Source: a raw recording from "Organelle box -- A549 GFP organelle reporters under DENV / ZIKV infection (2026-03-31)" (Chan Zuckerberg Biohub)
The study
Live A549 human lung adenocarcinoma cells, each well carrying one GFP-tagged organelle marker, are imaged in 3D every 6 h on a spinning-disk confocal. Wells are uninfected (two replicates), Dengue-infected or Zika-infected.

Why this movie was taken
It is one of 9 fields from Zika well D6 with the RAB11A marker, part of a systematic collection comparing organelles across conditions; it was not chosen for what it shows. Left panel: GFP-RAB11A (recycling endosomes), shown as the archive's maximum projection, which may not span the full cell depth; gamma 0.7, fixed contrast, brightest parts may saturate. Right panel: label-free phase of the same field, one plane, reconstructed from brightfield. No channel reports which cells are infected. There are only 4 frames, at 0, 6, 12 and 18 h after the first; filming began a few hours after virus was added (exact delay and dose not given). Scale 0.352 µm per pixel, each panel about 210 µm wide. Cells can move, divide or detach unseen between frames. Bleaching, drift and focus are uncorrected. Fields of one well may overlap and are not independent replicates.

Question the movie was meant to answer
Do the RAB11A signal's distribution and brightness, and the cells' shape and number, change over 18 h in a Zika-infected well, and does any change differ from uninfected or Dengue wells?

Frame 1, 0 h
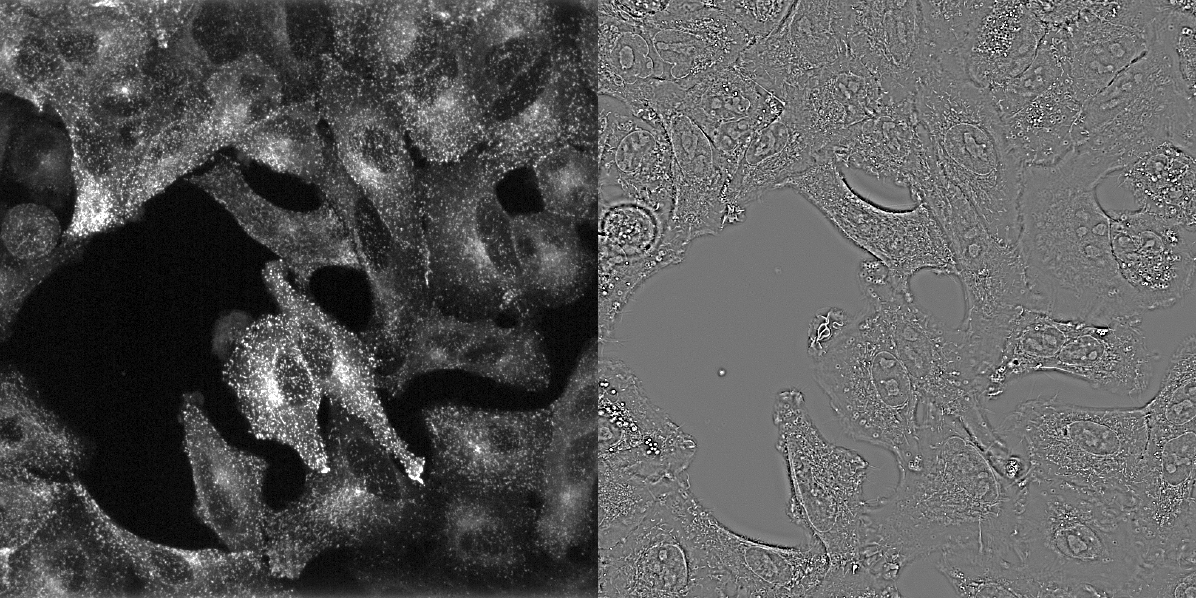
These A549 lung epithelial cells use RAB11A to return internalised cargo to the surface. From other work, active RAB11A sits on recycling-endosome membranes, recruits effectors that link them to dynein and myosin V, and so moves receptors and integrins between a compartment near the centrosome and the plasma membrane. Zika replicates on ER membranes and leaves through the secretory pathway; RAB11 has been implicated in flavivirus trafficking elsewhere, so the series asks whether this network or cell survival changes.

At this point the network looks well organised: most cells carry hundreds of small, separate puncta through the cytoplasm, and several concentrate signal beside the nucleus, consistent with a pericentrosomal recycling compartment. Puncta also crowd into the tip of an elongated cell and a corner bordering the open gap, which may reflect delivery to protrusions or simply thicker cytoplasm. The bright neighbours at the gap probably express more tagged protein, since brightness varies widely between cells.

The layer is already incomplete, but most cells are spread and adherent, with clear nuclei and nucleoli in phase. One cell at the left edge is rounded, either dividing or dying, and a few are densely granular. None of this identifies infected cells; it is the baseline, already hours after virus addition.

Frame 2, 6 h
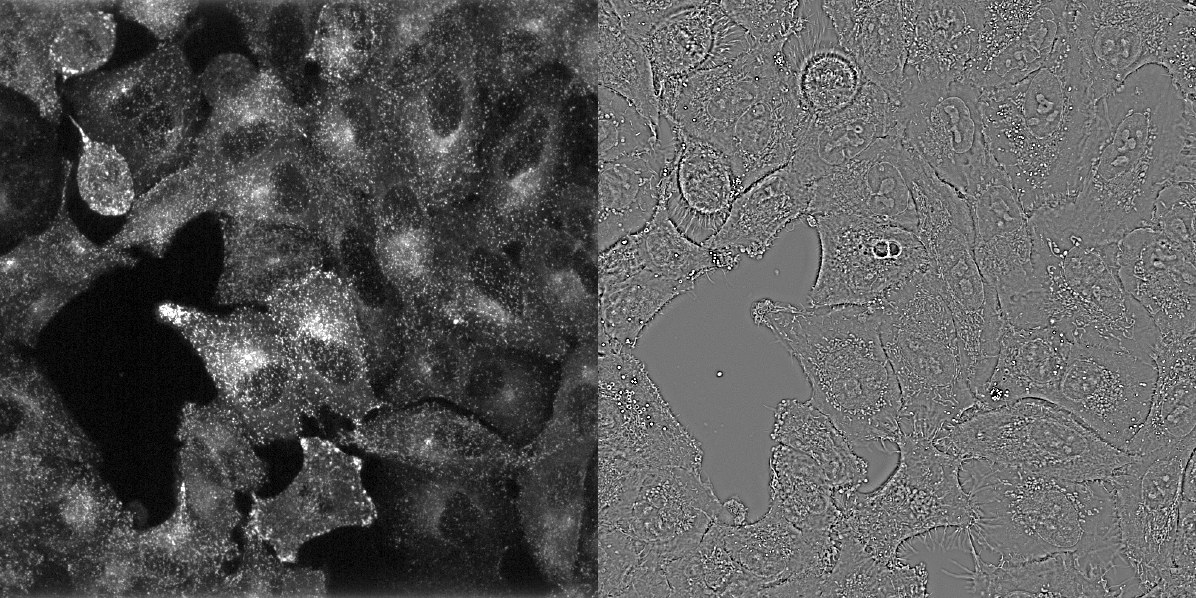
The epithelial cells are closing the gap by spreading and migrating, and most keep an intact recycling network. Cells have advanced along its margins, cutting it from about 6,500 to 3,500 µm², and sealed several smaller holes elsewhere, so adhesion and motility still work well across most of the layer. The two strongly expressing cells beside the gap have changed shape. In one, RAB11A packs into a blunt projection reaching into the gap, and its juxtanuclear cluster lies on that side of the nucleus. This fits a recycling compartment turned toward the protrusion to supply membrane and integrins, though a thick tip would also look bright.

Behind them the layer is giving way locally. One compact, concave-edged cell has no clear juxtanuclear cluster and carries coarse RAB11A spots along its margin, while fine retraction fibres span the widened spaces around it. It has probably contracted, with recycling carriers gathered at the retracting edge.

Several other cells have rounded up, some still anchored by retraction fibres; one holds dense RAB11A in its body and a thin tether. This is probably mitotic rounding, but early detachment is possible. The cell rounded at 0 h can no longer be identified, so its fate is unknown.

One spread cell has two large, round, vacuole-like bodies, too little to indicate infection. Nothing yet points to widespread Zika damage.

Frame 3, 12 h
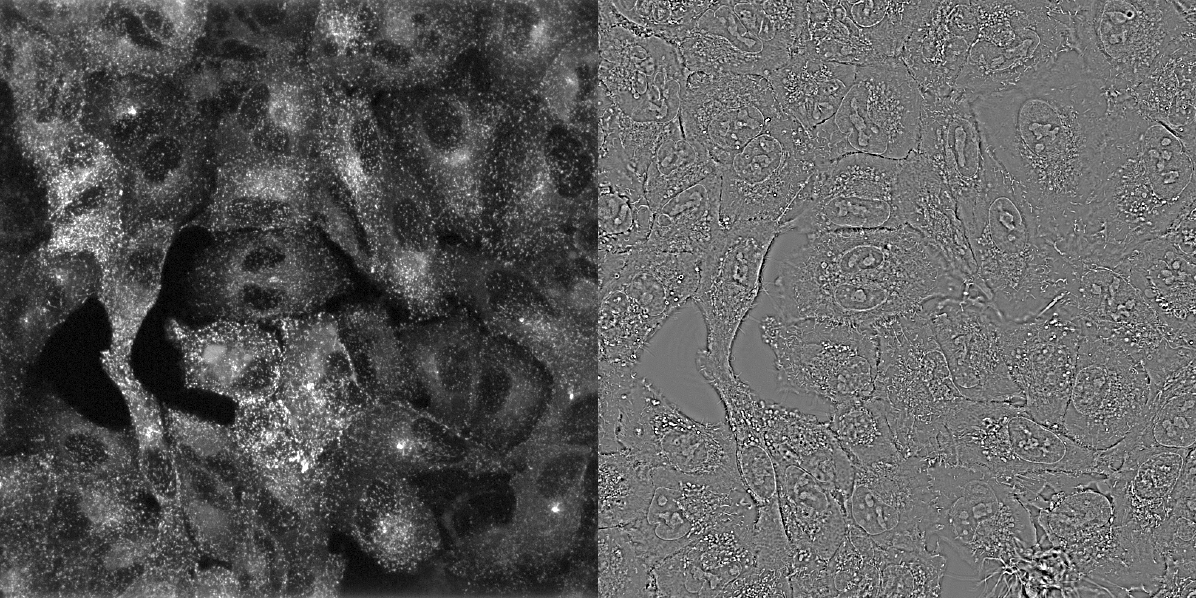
The epithelial cells are still repairing the layer: an elongated cell now bridges the gap, dividing it into two smaller holes of roughly 700 to 800 µm² each, with RAB11A puncta along its narrow body. Most of the space around the contracted cell of 6 h has also filled. The bright cell that reached into the gap has pulled its projection back to a stub. Its bright, grainy juxtanuclear cluster has given way to smooth, dimmer patches, with puncta spread around them, and a fainter smooth haze lies beside the nucleus of its bright neighbour. Loss of polarity, RAB11A leaving endosomes, or an infection-related rearrangement could explain this; two strongly expressing cells cannot decide.

The rounded cells of 6 h are gone, and two similarly bright, adjacent spread cells lie near where the tethered one stood. They are probably its daughters, which favours mitotic rounding over detachment. At the gap, two nuclei share one apparent outline with RAB11A between them, so the cell may be binucleate or just divided.

Several cells show compact juxtanuclear foci, consistent with pericentrosomal recycling compartments. Granules beside many nuclei have become more prominent in phase, perhaps lysosomes, lipid droplets or vacuoles. One clumped, spiky body low in the field is probably a dying cell, but most cells stay spread, without widespread damage.

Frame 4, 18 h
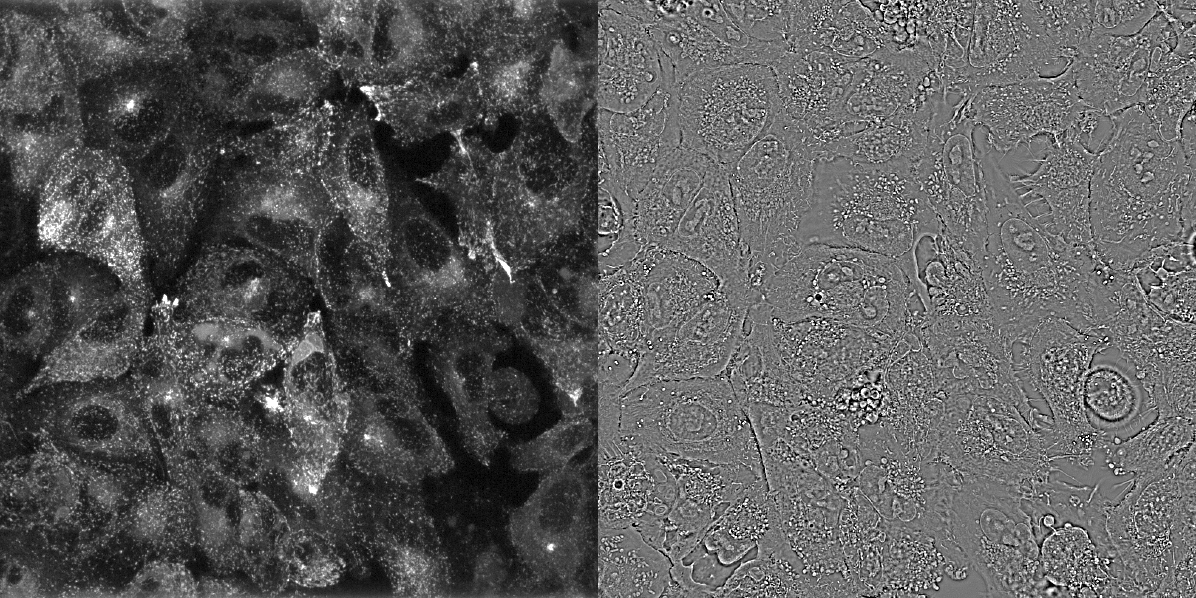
The layer is now both healing and losing cells. Spreading neighbours have closed nearly all of the central gap, but cells to its right have pulled back, opening new spaces, roughly 500 to 1,200 µm² in all, several crossed by fine retraction fibres. RAB11A packs into the tips of several narrow cells there and at the old gap, perhaps recycling membrane piling up as edges retract, or simply thicker cytoplasm.

The cytoplasm of most cells has also become more granular: bright phase granules crowd around many nuclei and cover about twice the share of cell area they did at 0 h. Lysosomes, lipid droplets or stress vacuoles are possible, and focus may contribute.

Blebbed, bubbly clumps now appear in several places, probably dying cells. The central one coincides with a dense RAB11A aggregate where a strongly expressing cell lay at 12 h. A smooth round cell at a new gap could instead be mitotic.

The smooth juxtanuclear patches persist, and in the bright neighbour the haze has become sharply rimmed bodies beside the nucleus, so this looks like a lasting compartment rather than a passing loss of polarity. Zika gathers ER beside the nucleus in other work (PMC10754076), but tagged-protein excess could also explain them. The paired nuclei still share one outline, favouring a binucleate cell. Most cells keep puncta and compact foci, so the damage remains local.

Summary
A549 cells use RAB11A-marked recycling endosomes to return internalised receptors and adhesion molecules to the surface; in other work, motors move these endosomes between a pericentrosomal compartment and the cell edge. At 0 h most cells carried scattered puncta, some with a juxtanuclear focus, around a large gap in the layer. By 6 h neighbouring cells had halved the gap, and one strongly expressing cell packed RAB11A into a projection pointing into it, while a contracted cell behind it carried RAB11A along its margin. Several other cells had rounded, probably for mitosis, since by 12 h two similarly bright spread cells lay near where one of them had been. At 12 h an elongated cell bridged the gap, and the projecting cell had shortened and gained smooth RAB11A patches beside its nucleus. By 18 h the original gap was nearly closed, yet cells to its right had pulled back on retraction fibres, several blebbed, probably dying, clumps had appeared, and the cytoplasm of most cells had become more granular. Most cells kept their puncta, so repair and recycling-endosome organisation largely persisted while local damage grew.

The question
This movie answers the within-well part, and a small comparison with one other field of this well, three uninfected fields and one Dengue field answers the rest only tentatively. Mean RAB11A signal over cell area stayed within about 10% of its starting value, and was similarly steady in the uninfected and Dengue fields; bleaching, focus and saturation limit finer claims. Its distribution changed in a few cells: smooth or rimmed juxtanuclear patches at 12 and 18 h, and dense accumulations at retracting edges and beside a blebbed clump. Cell shape changed clearly, with spreading throughout, a local contraction at 6 h, and wider retraction and blebbing at 18 h. The filled gap suggests more cells, but migration and division are not separable and nuclei were not counted. Uninfected fields also closed their gaps and showed rounded cells, bright RAB11A tips and occasional clumps, so none of these is specific to Zika. Granularity is the best candidate for a difference: granule-covered area roughly doubled here and in the second Zika field, rose by about a third in the Dengue field, and showed no consistent rise in the uninfected fields. One infected well without infection labels cannot prove the cause.

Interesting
1. Smooth juxtanuclear RAB11A patches appeared in a strongly expressing cell at 12 h, with a fainter haze in its neighbour that was sharply rimmed by 18 h. Similar rimmed bodies appear in bright cells of another field of this well at 18 h, and none was seen in the few bright uninfected or Dengue cells inspected. They could be enlarged recycling compartments, signal around infection-remodelled ER, or an overexpression effect. I am confident of the pattern but not its cause. Co-stain for viral envelope or double-stranded RNA, ER and transferrin receptor, and compare uninfected cells matched for expression.

2. RAB11A was dense in narrow tips beside the newly opened spaces at 18 h. Recycling carriers may accumulate as edges retract, or thicker cytoplasm may explain it; confidence in accumulation is low to moderate, and uninfected cells show such tips too. Image every few minutes with a cytosolic volume marker, and perturb myosin V.

3. Granules covered about 2.4% of cell area at 0 h and 4.6% at 18 h in phase. They could be lipid droplets, lysosomes or stress vacuoles, and focus or crowding may contribute; confidence in the increase is moderate and in a Zika cause low. Stain with BODIPY and LAMP1 alongside a viral marker, and measure granularity across all wells.

